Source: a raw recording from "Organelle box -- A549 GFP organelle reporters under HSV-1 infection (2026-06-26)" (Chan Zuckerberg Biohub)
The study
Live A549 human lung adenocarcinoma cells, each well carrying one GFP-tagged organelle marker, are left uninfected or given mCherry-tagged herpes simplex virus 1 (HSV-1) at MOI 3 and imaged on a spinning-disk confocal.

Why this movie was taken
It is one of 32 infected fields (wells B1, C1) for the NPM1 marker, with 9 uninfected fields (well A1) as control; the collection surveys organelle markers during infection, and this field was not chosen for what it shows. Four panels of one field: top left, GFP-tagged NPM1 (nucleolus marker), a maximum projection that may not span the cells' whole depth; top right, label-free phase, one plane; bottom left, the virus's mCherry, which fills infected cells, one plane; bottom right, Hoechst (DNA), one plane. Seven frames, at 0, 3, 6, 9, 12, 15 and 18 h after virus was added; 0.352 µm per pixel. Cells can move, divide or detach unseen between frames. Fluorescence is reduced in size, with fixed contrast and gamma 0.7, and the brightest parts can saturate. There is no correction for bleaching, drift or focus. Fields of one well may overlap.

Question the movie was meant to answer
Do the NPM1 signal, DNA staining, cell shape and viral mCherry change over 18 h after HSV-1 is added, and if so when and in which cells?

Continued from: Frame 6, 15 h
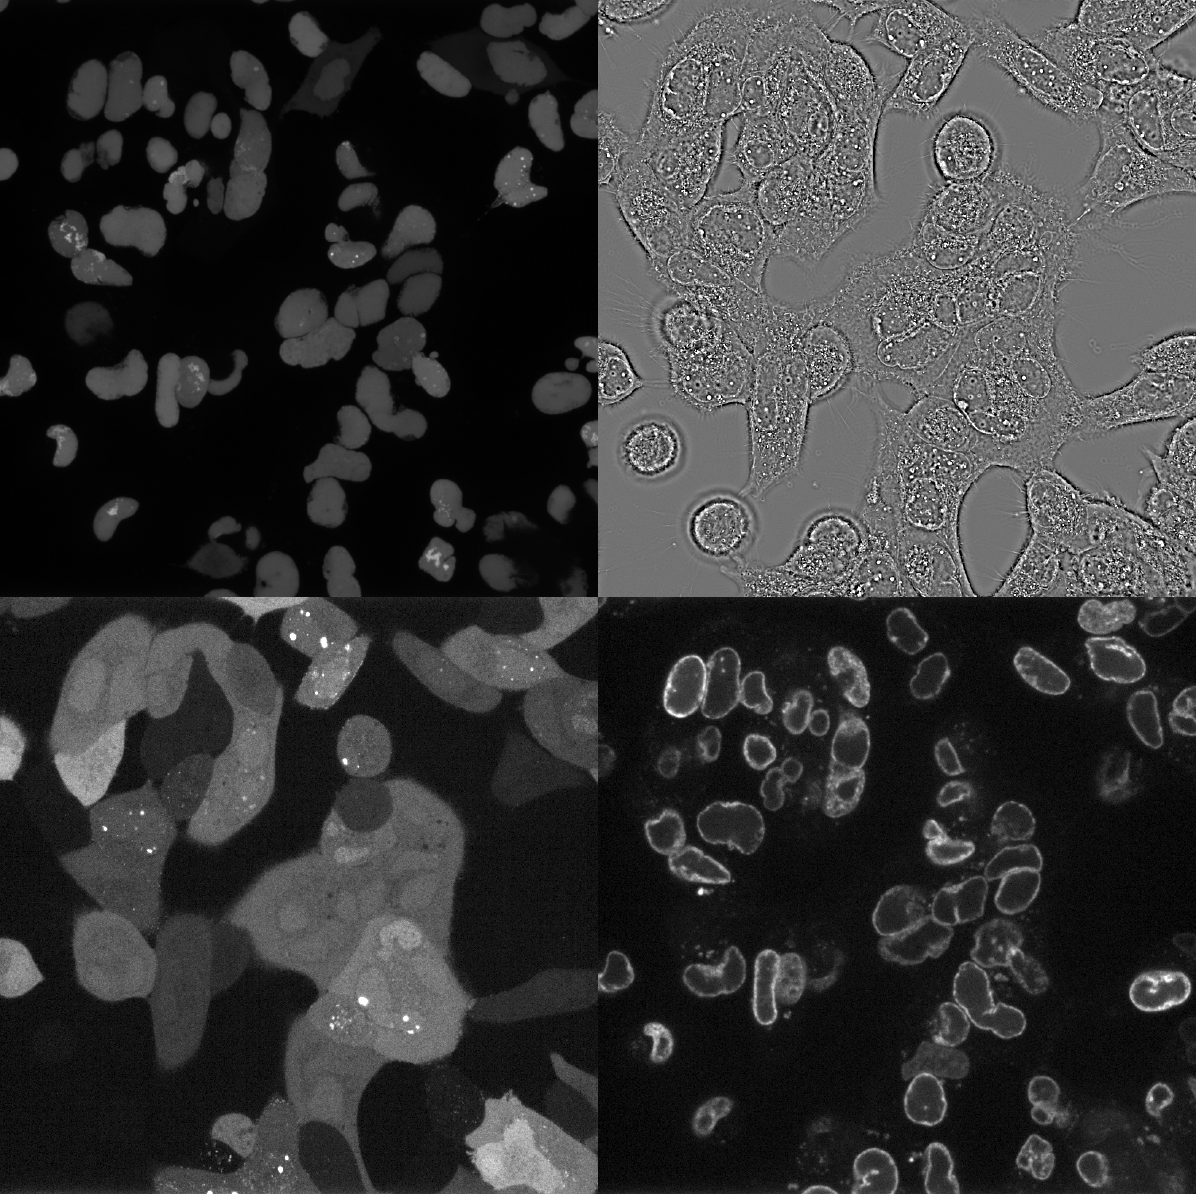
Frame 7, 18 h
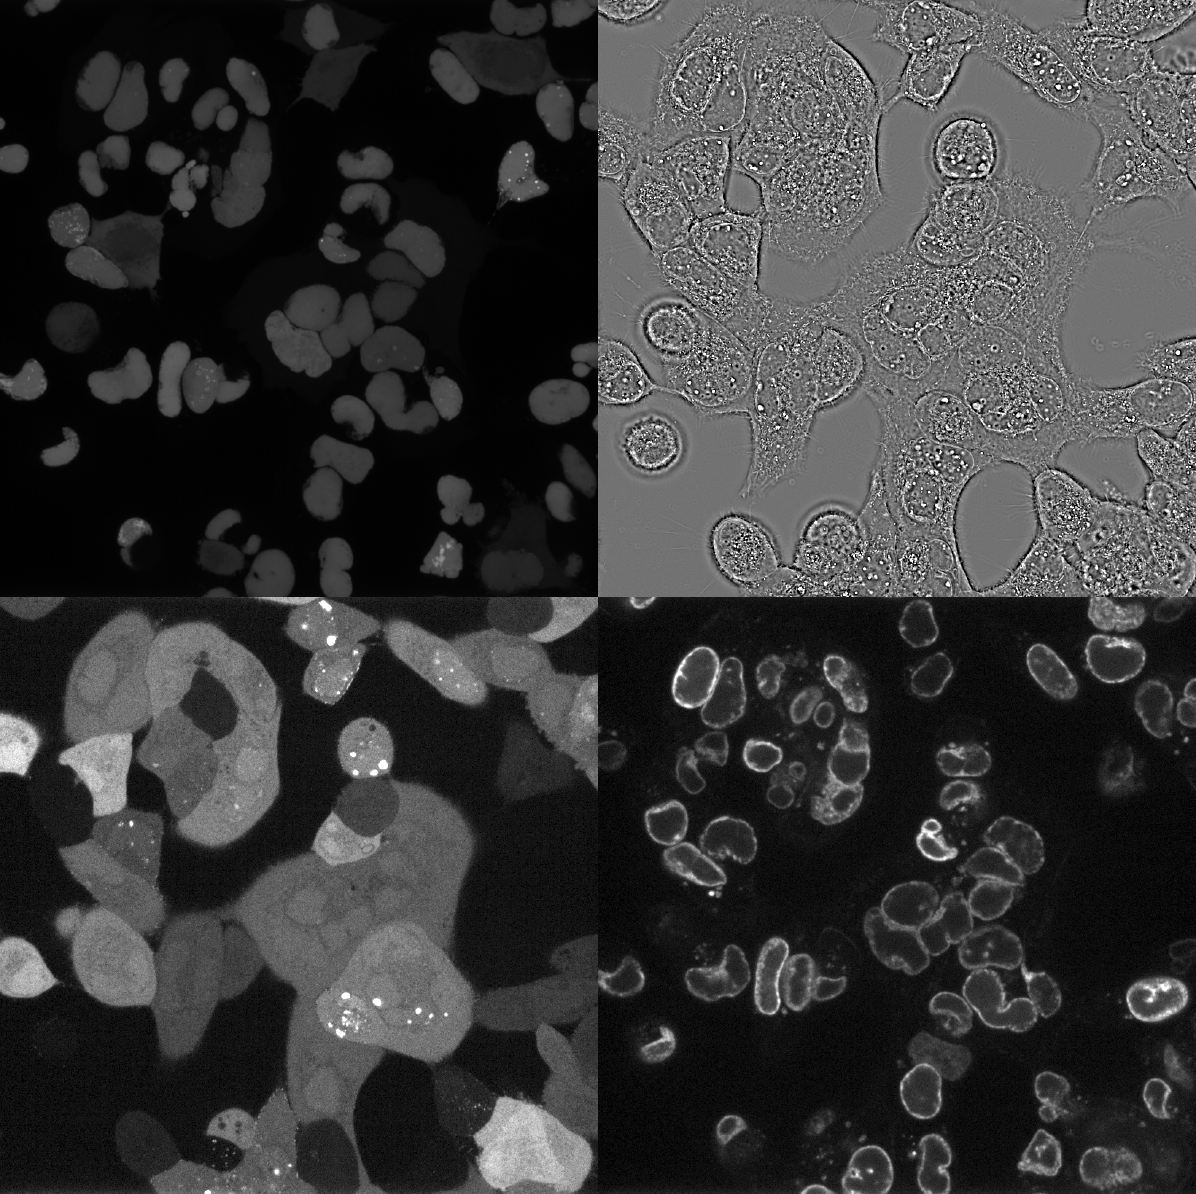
Late infection is breaking down the separation of nucleus from cytoplasm, and some borders between cells stay lost. The central shared area persists at an unchanged, even mCherry level, supporting the earlier fusion reading; its brighter neighbour still has an edge, and a small cell at its top is now distinctly brighter, so that one had probably not merged. At the upper left, the arch already shared by several nuclei is brighter, and a shoulder cell much dimmer than the arch at 15 h now nearly matches it. A thin outline remains there, so late expression catching up is as likely as fusion. Two cells at the left that matched at 15 h now differ with a clear border, so equal mCherry alone does not prove fusion.

Three puncta-bearing cells, at the left, top and upper right, now hold NPM1 at about equal levels in nucleus and cytoplasm, or slightly less in the nucleus, while Hoechst rims remain. Fainter cytoplasmic NPM1 surrounds the fused nuclei and appears in a cell at the lower right. Leakage through impaired pores, known late in HSV-1 infection [PMC6584977], or altered transport could explain this without complete nuclear breakdown.

The lower of the two rounded lower-left cells is now clearly, though faintly, mCherry-positive, so its rounding came before clear reporter signal. NPM1 clusters persist in a few nuclei, so nucleolar dispersal remains incomplete.

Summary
HSV-1 takes over the nucleus first and later appears to loosen boundaries within and between cells. At 0 h the A549 sheet was mostly spread, and many nuclei held NPM1 in lobed nucleoli, consistent with active ribosome production. At 3 h some nucleoli looked looser, before any detectable viral mCherry. At 6 h the first faintly mCherry-positive cells included nuclei whose DNA was hollowed out and rimmed, probably because replication compartments were pushing chromatin outward. At 9 h about twenty cells were positive, many dimly. By 12 h most of the field was, with staggered onset that could reflect late starters or spread from neighbours. NPM1 became diffuse in most nuclei, consistent with granular-component dispersal, while gaps opened at 6 h and reached about 17% of the field; uninfected sheets closed theirs. From 12 to 15 h central neighbours converged on one mCherry level around several nuclei, suggesting fusion. Some cells also carried NPM1 in the cytoplasm while their Hoechst rim persisted. A minority of nuclei kept NPM1 clusters to the end.

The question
Yes, all four change. Viral mCherry is absent at 0 and 3 h, faint at 6 h, stronger at 9 h and widespread at 12–18 h. Rimmed DNA begins at 6 h in some early positives and reaches about three quarters of nuclei by 15 h, against at most about 16% in three uninfected fields at any time, making it the closest match to infection. Nuclei lacking clear NPM1 enrichment rise from 8% at 0 h to 25% at 3 h, 70% at 12 h and 86% at 18 h; uninfected nuclei keep their nucleoli for 18 h, so bleaching does not explain the dispersal. The 3 h loosening precedes mCherry and is only partly shared by uninfected cells. Retraction also affects mCherry-negative cells, but two rounded ones showed rimmed DNA while the reporter was barely detectable, so negative cells are not proven uninfected. Two other infected fields, one from another well, follow the same course. Shorter intervals and cell tracking are needed to order events within a cell.

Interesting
1. Infected neighbours appear to fuse at the centre by 15 h: the brighter one dimmed by about a fifth as the dimmer one rose, and the level then held. Viral glycoproteins could be joining membranes, perhaps helping spread. Fairly sure there, less so for the upper-left arch (continuous from 12 h), because two left cells with equal mCherry at 15 h had a clear border at 18 h. Test with mixed cells carrying two cytoplasmic dyes, a membrane marker, and gB- or gD-blocking antibody.

2. NPM1 fills the cytoplasm of a few infected cells, two at 15 h and at least four at 18 h, three with no nuclear excess left, although the Hoechst rim persists. The envelope may leak or transport may change. The redistribution is clear and recurs in another infected well; its cause is uncertain. Uninfected cells also show cytoplasmic NPM1, at mitosis and briefly beside a lobed nucleus. Test with a nuclear-import reporter, lamin imaging and NPM1 photobleaching.

3. One NPM1-filled cell body shows no nucleus at any time and never fills with mCherry, although its neighbours do. Without a nucleus the viral genome could not be expressed, so it may be a natural control showing that the reporter is made in each cell. Probable, from one example; a nucleus outside the Hoechst plane is unlikely because NPM1 shows none. Test by infecting deliberately enucleated cells.

4. Kidney- or crescent-shaped nuclei around a granular bay appear from 9 h and become common by 18 h. Clustered organelles or centrosomes, or a weakened lamina, might indent them. Moderate confidence: about half of isolated nuclei were clearly indented or lobed at 18 h, against a quarter at 0 h and at most about 15% in uninfected fields. Test with Golgi, centrosome and lamin markers and microtubule depolymerization.

